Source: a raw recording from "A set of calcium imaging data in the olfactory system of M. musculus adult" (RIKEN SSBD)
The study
The authors use in vivo two-photon GCaMP imaging in adult mice to record sensory neuron cell bodies, their axon terminals in olfactory bulb glomeruli, and mitral/tufted cells, comparing activity during nasal airflow and during odors at several dilutions.

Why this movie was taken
It is one trial of a concentration series that also includes blank, other acetophenone and guaiacol trials. The mouse is tracheotomized, with artificial sniffing, one cycle per 0.6 s (inferred). GCaMP3 (brighter when calcium rises) is in mitral/tufted cells, probably their dendrites in glomeruli (inferred). Odor: acetophenone 1:2700, read from the file label. Stimulus times are not recorded; onset near 55 s is inferred from sampled trials of the series, and offset is unknown. Both panels show the same 505 x 24 µm strip. Top: fluorescence, gray. Bottom: dF/F against the 48-53 s mean: black no change, red +30%, yellow +80%, white +150% or more, blue -25%, cyan -50%; 4 µm blur, detector offset not subtracted. 198 frames, 0.111 s apart, each the mean of 3 scans, cover 48.0-69.8 s of a 73 s recording. No motion or bleaching correction, so drift can mimic signal changes. The trial may be uneventful.

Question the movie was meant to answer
Does mitral/tufted calcium change during this odor trial, and if so where along the strip, when and in which direction?

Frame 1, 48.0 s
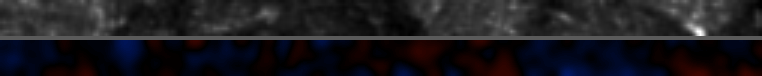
Mitral and tufted cells are the output neurons of the olfactory bulb. Each typically sends one apical dendrite into a single glomerulus, where it branches into a tuft and receives glutamate from the axons of sensory neurons that all express the same odorant receptor. Firing and synaptic drive let calcium into the tuft, and GCaMP3 brightens. Periglomerular and granule cells inhibit these neurons, so an odor can raise calcium in one glomerulus and lower it in another. Airflow alone can also drive sensory neurons mechanically, so the artificial sniffs may already sustain some activity before the odor arrives. The trial asks how acetophenone at 1:2700 changes that activity.

At 48.0 s, about 7 s before the inferred onset, the mitral/tufted cells appear to be at baseline. Their resting GCaMP3 fluorescence outlines several patches of fine-textured neuropil, probably dendritic tufts in different glomeruli, separated by dimmer gaps. One small, intense spot near one end may be a thick dendrite or a cell body cut by the strip. Calcium departs from the baseline mean only in weak, scattered patches of both signs, and no patch of neuropil stands out as a whole. That fits noise, slight movement or sniff-linked fluctuation, which a single frame cannot separate.

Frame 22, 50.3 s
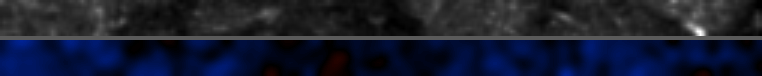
The mitral/tufted cells are still at baseline about 5 s before the inferred odor onset, but that baseline pulses with the artificial sniff, so the widespread weak dip at 50.3 s is probably a trough of the rhythm rather than inhibition. At the end away from the bright spot, calcium crested near 48.1, 48.8, 49.3 and 50.0 s (+7-8%) and sank near 48.4, 49.1, 49.7 and 50.3 s (-7 to -9%), one swing per 0.6 s cycle with no lasting trend. Each sniff may drive sensory neurons mechanically, sending brief glutamate input to the tufts, with calcium falling between sniffs.

The swings are largest at that end, smaller in the neuropil around the bright spot and in the large patch, and undetectable in the dim middle, where the unsubtracted offset mutes dF/F and airflow-driven input may also be weak. Near 49.5-49.7 s a central patch was raised while the neuropil at one end was low, so the patches do not always change together. The tissue holds its place sideways to within about 0.1 µm, but sniff-linked movement in depth could do much the same, so a neural rhythm is not established. An odor response must outlast or exceed these swings.

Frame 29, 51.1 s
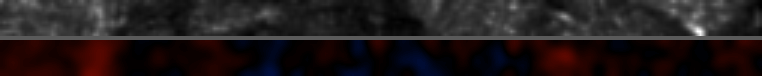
The mitral/tufted cells are still at baseline, and their sniff-length rhythm continues. The neuropil at the end away from the bright spot dipped at 50.3 s, peaked near 50.5 s (about +6%), was low again by 50.9 s (about -9%) and rose by 51.1 s. That is again about 0.6 s per cycle, one artificial sniff.

The patches do not follow it equally. At 50.5-50.7 s, when the first end was raised, the large patch beyond the dim middle stayed slightly low. Tufts in different glomeruli could differ this way if their sensory axons respond differently to airflow. The signal fell from above to below the mean in about 0.2 s, which does not rule out calcium: in beating heart cells GCaMP3 fluorescence decays in about 0.2 s (PMC4630588), so a pause in firing could dim it this fast. Small movements in depth, from airflow or the mouse's own tracheal breathing, could also contribute. No patch holds a gain or loss.

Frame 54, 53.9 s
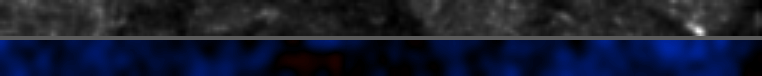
The mitral/tufted cells are still pulsing around baseline about 1 s before the inferred odor onset, so the widespread dip at 53.9 s is probably another trough, not odor-evoked inhibition. At the end of the strip opposite the bright spot, calcium crested at 51.2, 51.8, 52.3, 53.0 and 53.5 s (+5-10%) and sank between, most recently at 53.3 and 53.9 s. The regular 0.6 s spacing strengthens the link to airflow. It does not show whether sensory input or breathing-related movement causes it.

The neuropil around the bright spot departs from this pattern. From about 52.6 s it swung around a lower level: it was slightly low at 53.0 s, when most other patches were raised, reached about -10% at 53.3-53.4 s, eased to -3% at 53.5 s and was back near -10% at 53.9 s. Local inhibition could do this, but so could a slight focus shift, and the same patch dipped at 52.0 s and recovered by 52.4 s. Only a loss that persists through several sniffs would count as suppression.

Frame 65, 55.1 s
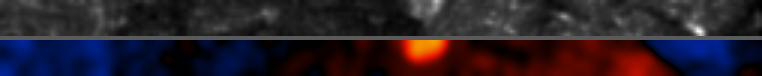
A few mitral/tufted cells are now probably receiving strong odor-driven input. Between 54.97 and 55.08 s, in a single frame step, a compact structure about 20-25 µm wide, at the border between the dim middle and the large neuropil patch, rose from baseline to about +50-60%. This far exceeds the earlier swings, and nearby neuropil kept its texture, so movement is unlikely. The timing matches the inferred odor onset. The structure is cut off by the strip's edge, so it could be the margin of a neighbouring glomerulus's tuft or a tufted cell body.

The large patch had crested with the far end at 54.8 s, an ordinary sniff swing that was fading by 55.0 s. At 55.1 s it parted from that rhythm: it rose to about +7-12% just as the far end reached its usual trough, near -9%. That weak rise is probably the first odor-driven calcium there. It stops at an oblique border, and the neuropil around the bright spot beyond it dipped to about -10%. Such a sharp divide suggests that separate glomeruli are behaving differently, perhaps with lateral inhibition of the dipping one. Neither dip is deeper than earlier troughs, however, so suppression needs several more sniffs to establish.

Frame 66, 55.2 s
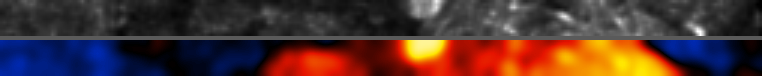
Odor-driven input is now probably reaching the mitral/tufted tufts of several glomeruli, within the same sniff. In about 0.1 s the compact structure climbed from about +50-60% to beyond +100%, and the large neuropil patch jumped from a weak rise to about +20-30% on its side nearest the dim middle and +45-75% toward the oblique border. A separate patch in the dim middle joined at about +35%, and its true gain may be larger because the offset mutes it. Fine processes brightened in place without shifting, so calcium entry explains this better than movement.

The compact structure led by about one frame. Its sensory axons may be more sensitive to acetophenone, or it may belong to a tufted cell; tufted cells have been found to fire earlier in the sniff than mitral cells (PMC7378796), although the inhalation-linked calcium responses of the two overlapped in another study (PMC6597857).

The neuropil around the bright spot and the far end stayed low, so the response is selective. The far end, at about -12%, is now slightly deeper than any earlier trough, at the point in the cycle where it should be turning upward. Lateral inhibition is possible, but one missed upturn cannot establish it.

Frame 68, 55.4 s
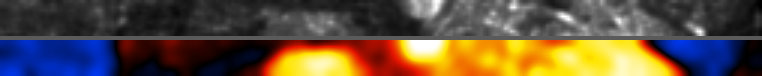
Mitral/tufted tufts in the responding glomeruli are probably filling with calcium under the first odor-laden sniff, and the rise is already slowing. Almost all of the gain came in one 0.1 s step: by 55.3 s the compact structure approached +150%, where the display saturates, and the large neuropil patch reached roughly +50-115%, with little more added in that patch by 55.4 s. Weakening sensory input late in the sniff, feedback inhibition or GCaMP3's own kinetics could each explain the slowing.

The patch in the dim middle started later but jumped from about +35% to about +100-120%, so its late start did not mean weak drive. Its edges stayed sharp as its neuropil brightened in place, as expected if its tuft belongs to a separate glomerulus.

The far end slid to about -17% and the neuropil around the bright spot to about -13%. The far end's next sniff crest was due near 55.4 s and did not come, the first cycle it has skipped. This divergence argues against a uniform focus shift and makes lateral inhibition more plausible, but the loss has yet to last several sniffs.

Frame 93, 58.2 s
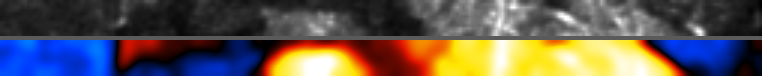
The mitral/tufted cells are holding a divided odor response through about five sniffs: sustained drive in some glomeruli, suppression in others. Calcium in the large patch rose and fell with each 0.6 s sniff, between about +60 and +130%, and in the dim-middle patch between about +90% and +150% or more, so sensory input probably renews each cycle. A thin process bordering the far end joined from 55.9 s, pulsing to +20-30% in step with them.

The far end settled near -25% by 56.2 s and its own sniff swings almost vanished, shrinking from about ±8% to ±1%. Movement would have continued, so this is probably suppression of airflow-driven activity, by lateral inhibition through periglomerular or granule cells or by reduced sensory input. The neuropil around the bright spot stayed near -15% but kept small swings.

Individual structures also diverge. A thin process crossing the large patch, probably one dendrite, lit up partly by 55.9 s and along its visible length by 56.3 s, then stayed bright: a late-recruited cell. The compact structure instead fell from about +150% to +50% between 56.3 and 57.3 s, with small rebounds about 0.1 s ahead of its neighbours' crests. It may be a large tufted cell body or the margin of another tuft, silenced by adaptation or feedback inhibition.

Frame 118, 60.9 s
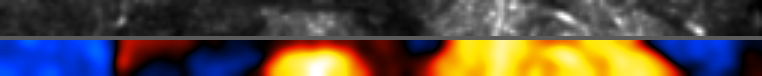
The compact structure is shutting down while its neighbours stay driven. Its calcium signal fell from about +50% at 58.2 s to roughly +20% by 58.6 s, neared baseline by 60.1 s and was slightly below it at 60.9 s. Each sniff still lifted it briefly until about 59.3 s, by less each time. The decline continued even when nearby neuropil rebounded, and that neuropil did not shift, so loss of firing explains it better than movement. Falling below baseline, if it lasts, would favour inhibition over adaptation alone, because the structure would also be losing its pre-odor activity.

The large and dim-middle patches remain strongly raised, so odor input has probably not ended. Their signal crests about every 0.6 s (58.3, 58.9, 59.5, 60.1 and 60.7 s) and sinks between, probably renewed drive at each sniff, and the thin process bordering the far end pulses to about +30% with them. The far end remains suppressed near -25% and almost without sniff swings; the neuropil around the bright spot stays near -10 to -18%, and neither is deepening.

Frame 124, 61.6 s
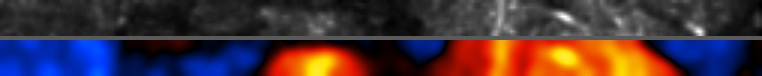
The mitral/tufted cells are probably losing odor drive across both responding glomeruli, perhaps because the odor is ending. From 61.3 to 61.6 s, the dim-middle patch fell from about +105-140% to +60-90% at its core and the large patch from about +50-130% to +15-75%. A trough is due at this point of the sniff, but this one is deeper than any since the response began. Such a shared fall fits weaker sensory input better than separate adaptation in each glomerulus, and fine processes stayed in place.

The large patch did not fall as one unit. Its side nearest the dim middle weakened by 61.1 s and barely rebounded, while the side near the oblique border strengthened until 61.3 s before dropping. It may contain more than one glomerulus, or cells with different drive. The long process remained brighter than its surroundings.

The compact structure stayed below baseline, near -12%, favouring inhibition. Suppression around the bright spot and at the far end eased near 61.4 s but partly returned by 61.6 s, so it has not clearly lifted.

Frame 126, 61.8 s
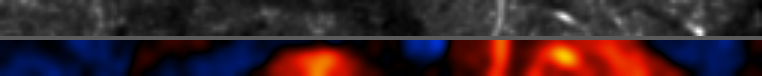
The mitral/tufted cells in both responding glomeruli are still losing calcium, which strengthens the case that odor drive is waning. The dim-middle patch slid from about +60-90% at its core to +40-55%, and the large patch from roughly +15-75% to +5-40%. The decline since 61.3 s is graded, as expected if input weakened and calcium cleared over several hundred milliseconds. The long process fell too, to about +40%, and the short bright process in the large patch from about +80% to +60%; the latter remains the brighter, perhaps a cell with stronger remaining drive.

The far end moved the opposite way: it was still near -19% at 61.7 s, then rose to about -6% by 61.8 s, just as its next sniff crest was due. Such opposed changes would fit lateral inhibition lifting as its driving glomeruli quiet, or a returning airflow-driven sniff response. That rise is no larger than earlier sniff-length swings, so lasting release is unproven. The neuropil around the bright spot and the compact structure remain below baseline, at about -8 and -14%.

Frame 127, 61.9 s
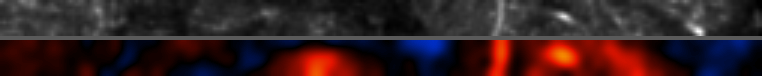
The mitral/tufted cells in both responding glomeruli have now lost calcium for about 0.6 s, one full sniff cycle, and the crest due near 61.9 s did not appear. This makes a between-sniff trough less likely and fading odor input more likely. In the large patch, neuropil dropped from about +5-40% to +0-30%, and its short bright process from about +60% to +45%. The dim-middle core fell by about a quarter, to roughly +25-45%. The long process also still stands out from its surroundings, near +35%, so that cell may have kept more drive, or its calcium may be clearing more slowly.

The far end kept rising, from about -6% to slightly above its pre-odor mean. Lifting inhibition remains plausible, as does a sniff of mostly clean air driving its sensory axons, and the gain is still within earlier sniff-sized swings. The neuropil around the bright spot has eased to about -5%, while the compact structure stayed near -15%, so recovery is not uniform. The compact structure's persistent low level continues to favour inhibition.

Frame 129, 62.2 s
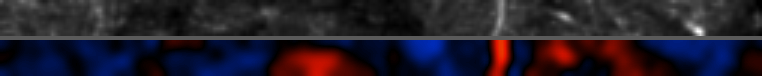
The mitral/tufted cells are still settling after the probable loss of odor drive, but individual processes are recovering at different rates. The short bright process in the large patch dropped from about +45% to +20% in roughly 0.2 s, so its earlier high level probably reflected a late decline rather than lasting extra drive. The long process slipped only slightly, from about +35% to just below +30%, while neuropil beside it fell a little below baseline. That cell may still be firing, or a thick dendrite may clear calcium more slowly; a shared loss of glomerular input alone does not explain the difference. The dim-middle core declined to about +20-25%.

The far end reversed its recent rise and slipped to about -4%, along with weak dips elsewhere. This fits the start of another sniff-length trough and gives no evidence of a rebound, yet the far end is far less suppressed than the -25% it held during the odor response, so inhibition may have partly lifted. The compact structure and the neuropil around the bright spot remain below baseline.

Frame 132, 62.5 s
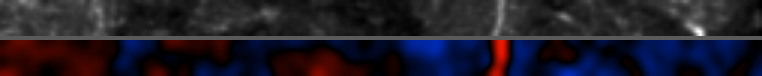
The far end's mitral/tufted neuropil is probably regaining its sniff-by-sniff activity as suppression lifts. It was at roughly -10% at 62.3 s, -4% at 62.4 s and reached about +6% by 62.5 s. This rise follows the crest at 61.9 s by about 0.6 s, one sniff cycle, and both went above the mean, so the case for release is stronger than at 62.2 s. The swing is already about as large as before the odor. Airflow could again be driving its sensory axons, though depth movement could also contribute.

The odor-driven glomeruli did not share this upswing. The dim-middle core sank to about +10-15%, and the short bright process fell close to baseline, consistent with calcium clearing without renewed odor drive. The long process stayed near +25%, favouring cell-specific firing or slow clearance over shared input. The compact structure remains lowest, near -15%, so its inhibition may be outlasting the odor response.

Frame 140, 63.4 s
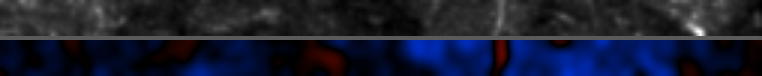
The mitral/tufted cells that responded to the odor are now sinking below their pre-odor activity, while the suppressed regions approach theirs. In the large patch, neuropil between the long process and the oblique border fell from a mixed 0 to -10% to roughly -8 to -15%, and no longer crests with the sniff. Lingering inhibition, an afterhyperpolarization or adapted sensory axons that respond less to airflow could each cause this undershoot. Bleaching or drift may contribute, but a uniform loss would not spare the far end.

The far end crested near 62.6 and 63.2 s at about +8-9%, its pre-odor height, with a dip at 62.8-62.9 s, which strengthens the sniff rhythm and the case for release. Neuropil around the bright spot recovered later, reaching slightly above baseline at 63.3 s before slipping back.

The long process faded from about +25% to +5-10% with little sniff rebound, so slow calcium clearance now looks likelier than continued firing. The dim-middle core is down to about +2%, and the compact structure stays near -17%.

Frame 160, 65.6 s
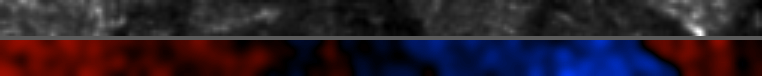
The mitral/tufted cells have split again, this time in reverse: regions suppressed during the odor now swing with the sniffs, while the large patch that had been driven stays below its pre-odor level. The far end crested at 63.8, 64.4, 64.9 and 65.6 s (+10-13%) with lows at or below its mean between, one crest per 0.6 s sniff. Neuropil around the bright spot rose with it, to about +10% at 65.6 s, so its suppression has probably lifted too.

The large patch held near -7 to -15%, lowest in the dimmer neuropil on the oblique-border side, through about four sniffs, even when its neighbours crested. That dimmer neuropil has also lost the rhythm itself: its sniff swings, about ±5% before the odor, are now under ±1%. Bleaching or drift would lower the level without abolishing the swings, so lingering inhibition or adapted sensory input is favoured. The long process dropped to baseline by 64.2 s and then merged with this undershoot, supporting slow clearance. The compact structure is no longer the lowest, perhaps recovering slightly, and the dim-middle core stays within a few percent of baseline.

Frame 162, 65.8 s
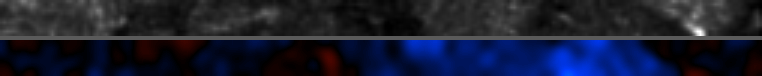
The mitral/tufted neuropil at the far end and around the bright spot is probably passing from the crest to the trough of one sniff cycle. The far end fell from about +13% at 65.6 s to around its pre-odor mean by 65.8 s, and the neuropil around the bright spot dropped from about +10% to near zero. A single fall of this size does not mean suppression has returned. It took about 0.2 s, within reach of GCaMP3 dimming as calcium clears, so a lapse of airflow-driven input between sniffs can explain it without movement, though a small shift in depth is not excluded.

The large patch hardly took part, staying near -9% on the side nearest the dim middle and -15% toward the oblique border, so its undershoot is still largely independent of the sniff swings. The compact structure slipped from about -10 to -17%, so the slight recovery suggested at 65.6 s was probably only a sniff-length swing; lasting inhibition remains plausible. The dim-middle core stays within a few percent of baseline.

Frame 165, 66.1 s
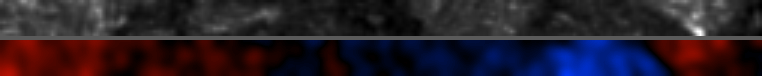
The mitral/tufted neuropil at the far end and around the bright spot is probably receiving the next sniff's airflow-driven input. Both regions were near their pre-odor mean through 65.9 s, rose together by 66.0 s and reached about +12% and +10% by 66.1 s, roughly one 0.6 s cycle after the 65.6 s crest. This confirms that the 65.8 s fall was a trough, not renewed suppression. The patch beside the far end rose weakly too.

Across the oblique border, the large patch's neuropil stayed near -10 to -18% as the bright-spot region crested. A divide this sharp argues against a uniform focus shift and supports separate glomeruli, one still inhibited or receiving adapted input.

The large patch's other side eased to about -4%, and the compact structure rose from about -17% to a similar level, beginning by 65.9 s, about a frame before the far end. The compact structure may therefore be regaining some sniff-linked activity, which weakens the case for lasting inhibition there, but one swing cannot establish recovery. The dim-middle core is near baseline.

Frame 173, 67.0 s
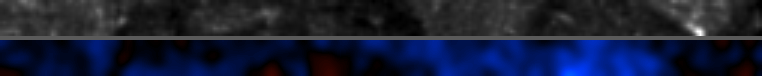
The mitral/tufted cells are probably back in an airflow-driven rhythm, with the undershoot confined to the large, formerly odor-driven patch and the compact structure at its edge. The far end crested at about +10% at 66.7-66.8 s, 0.6 s after its 66.1 s peak, and dipped to about -4% at 66.5 and 67.0 s. The patch beside it followed.

The neuropil around the bright spot shared the troughs, but its next crest, near 66.8-66.9 s, was weaker, so its sniff input may vary in strength. The troughs arrive within 0.2-0.3 s, yet fine processes stay as sharp in troughs as at crests and the tissue does not shift sideways, so nothing here requires breathing-linked movement.

The large patch's dimmer neuropil, on the oblique-border side, stayed near -14% through crests and troughs, as lingering inhibition, adapted input or slow local drift could produce. The compact structure rose to about -3% at 66.7 s, then sank again to -13%, favouring a repeated swing over steady recovery. The dim-middle core is near baseline.

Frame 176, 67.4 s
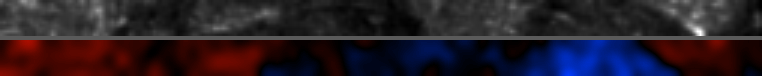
The mitral/tufted cells at the far end and around the bright spot are probably answering another sniff. Both regions lingered in the trough through 67.1 s, rose together by 67.2-67.3 s and reached about +11% and +7% by 67.4 s, about 0.6 s after the far end's previous crest. The patch beside the far end rose with them, to about +9%.

The large patch is split. Its side nearest the dim middle eased from about -10% to -2% by 67.4 s, about one frame after the far end rose, while the dimmer neuropil on the oblique-border side stayed near -13%. The first side may be regaining airflow-driven input, but one crest cannot show recovery. The other still fits lingering inhibition or adapted input, since it follows neither crest nor trough; slow local drift is not excluded. The compact structure remains slightly low, near -7%, and the dim-middle core is near baseline.

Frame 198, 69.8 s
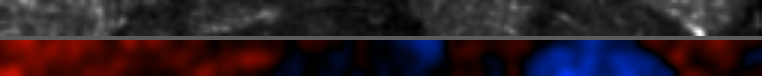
The mitral/tufted cells end the recording back in an airflow-linked rhythm, except where an undershoot has persisted for over 6 s. The far end crested at 67.9, 68.6, 69.1 and 69.8 s (+10-13%), one crest per 0.6 s sniff, with lows near -5% between. The patch beside it rose in step to about +8-15%, more than before the odor. The neuropil around the bright spot followed more weakly.

The large patch now looks like two units. Its brighter neuropil, nearer the dim middle, rose slightly above baseline at 69.1 and 69.8 s, while the dimmer neuropil on the oblique-border side stayed near -15% with almost no sniff swing. The divide follows a visible neuropil boundary, so they probably belong to different glomeruli, the second still inhibited or receiving adapted input; slow local drift remains possible but would not by itself remove the rhythm.

The compact structure kept small swings below baseline, reaching about -4% at 67.9 and 68.5 s and ending near -11%. It has recovered part of its loss but not its pre-odor level, so some inhibition may linger. The dim-middle core has settled near baseline.

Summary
Mitral and tufted cells are the olfactory bulb's output neurons. Their dendritic tufts receive sensory input within individual glomeruli, while local interneurons inhibit them. Before 55 s their calcium pulsed weakly with each 0.6 s sniff, by about ±8% at the far end. Between 55.0 and 55.4 s, calcium rose steeply in a compact structure, which may be a cell body or the edge of another tuft, then in a large neuropil patch and a patch in the dim middle. The two patches stayed raised for about 6 s, pulsing with each sniff between roughly +50 and +150%. A thin process bordering the far end pulsed in step with them. The far end held near -25% and almost lost its sniff swings, probably through lateral inhibition or reduced airflow-driven input; the neuropil around the bright spot fell to about -15%.

The compact structure faded from 56.3 s and was below baseline by 60.9 s. The two patches declined from 61.3 s, suggesting that odor input had ended. Afterwards the suppressed regions regained their sniff swings, while part of the large patch stayed near -15%, without swings, until 69.8 s.

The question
Mitral/tufted calcium does change, in both directions. It rises in the compact structure, the large patch and the dim-middle patch (55.1-55.4 s; see 55.2 s), and the patches remain raised until about 61.3 s (still visible at 61.8 s). It falls at the far end and around the bright spot, clear by 58.2 s. An undershoot follows on the oblique-border side of the large patch (65.6 and 69.8 s).

The movie answers clearly where, when and in which direction the large rises occurred. The series' blank trial shows none of them, and its far end keeps its sniff swings with no sustained loss, while acetophenone 1:100 repeats both the rises and the far-end loss, starting at the same time. Both are therefore probably odor-driven. The bright-spot loss is less certain, because the blank shows a similar one (about -12 to -18%, from 57 s), along with sniff-locked rises in another patch. Each condition is a single trial, and stimulus timing is inferred.

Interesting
1. The compact structure rose first, peaked near or above +150%, then fell below baseline while its neighbours stayed driven; it did the same at 1:100. This could be feedback inhibition cutting off one cell or tuft; adaptation alone explains the undershoot poorly. Confidence is high for the time course, low for identity, because the strip cuts it off. A larger field would identify it, and local GABA-A block would test inhibition.

2. The neuropil on the oblique-border side outlasted the odor with a loss of over 6 s and lost its sniff swings, while adjacent regions swung. Drift alone would not remove the rhythm, so lingering inhibition, afterhyperpolarization or adapted sensory axons are likelier. It was not seen there at 1:100, where other formerly driven neuropil undershot instead. Confidence in the regional loss is moderate to high, in its cause low. Imaging the sensory axons would separate input from inhibition.

3. A long process in the large patch lit up mainly at the second odor-laden sniff (55.7-56.3 s), about 0.5-1 s after its neighbours, at 1:100 too, and faded late. It may be a cell recruited by build-up of input over sniffs, with slow calcium clearance. Confidence is high for late recruitment, low for mechanism. Sniff-aligned trials with simultaneous electrical recording would test both.

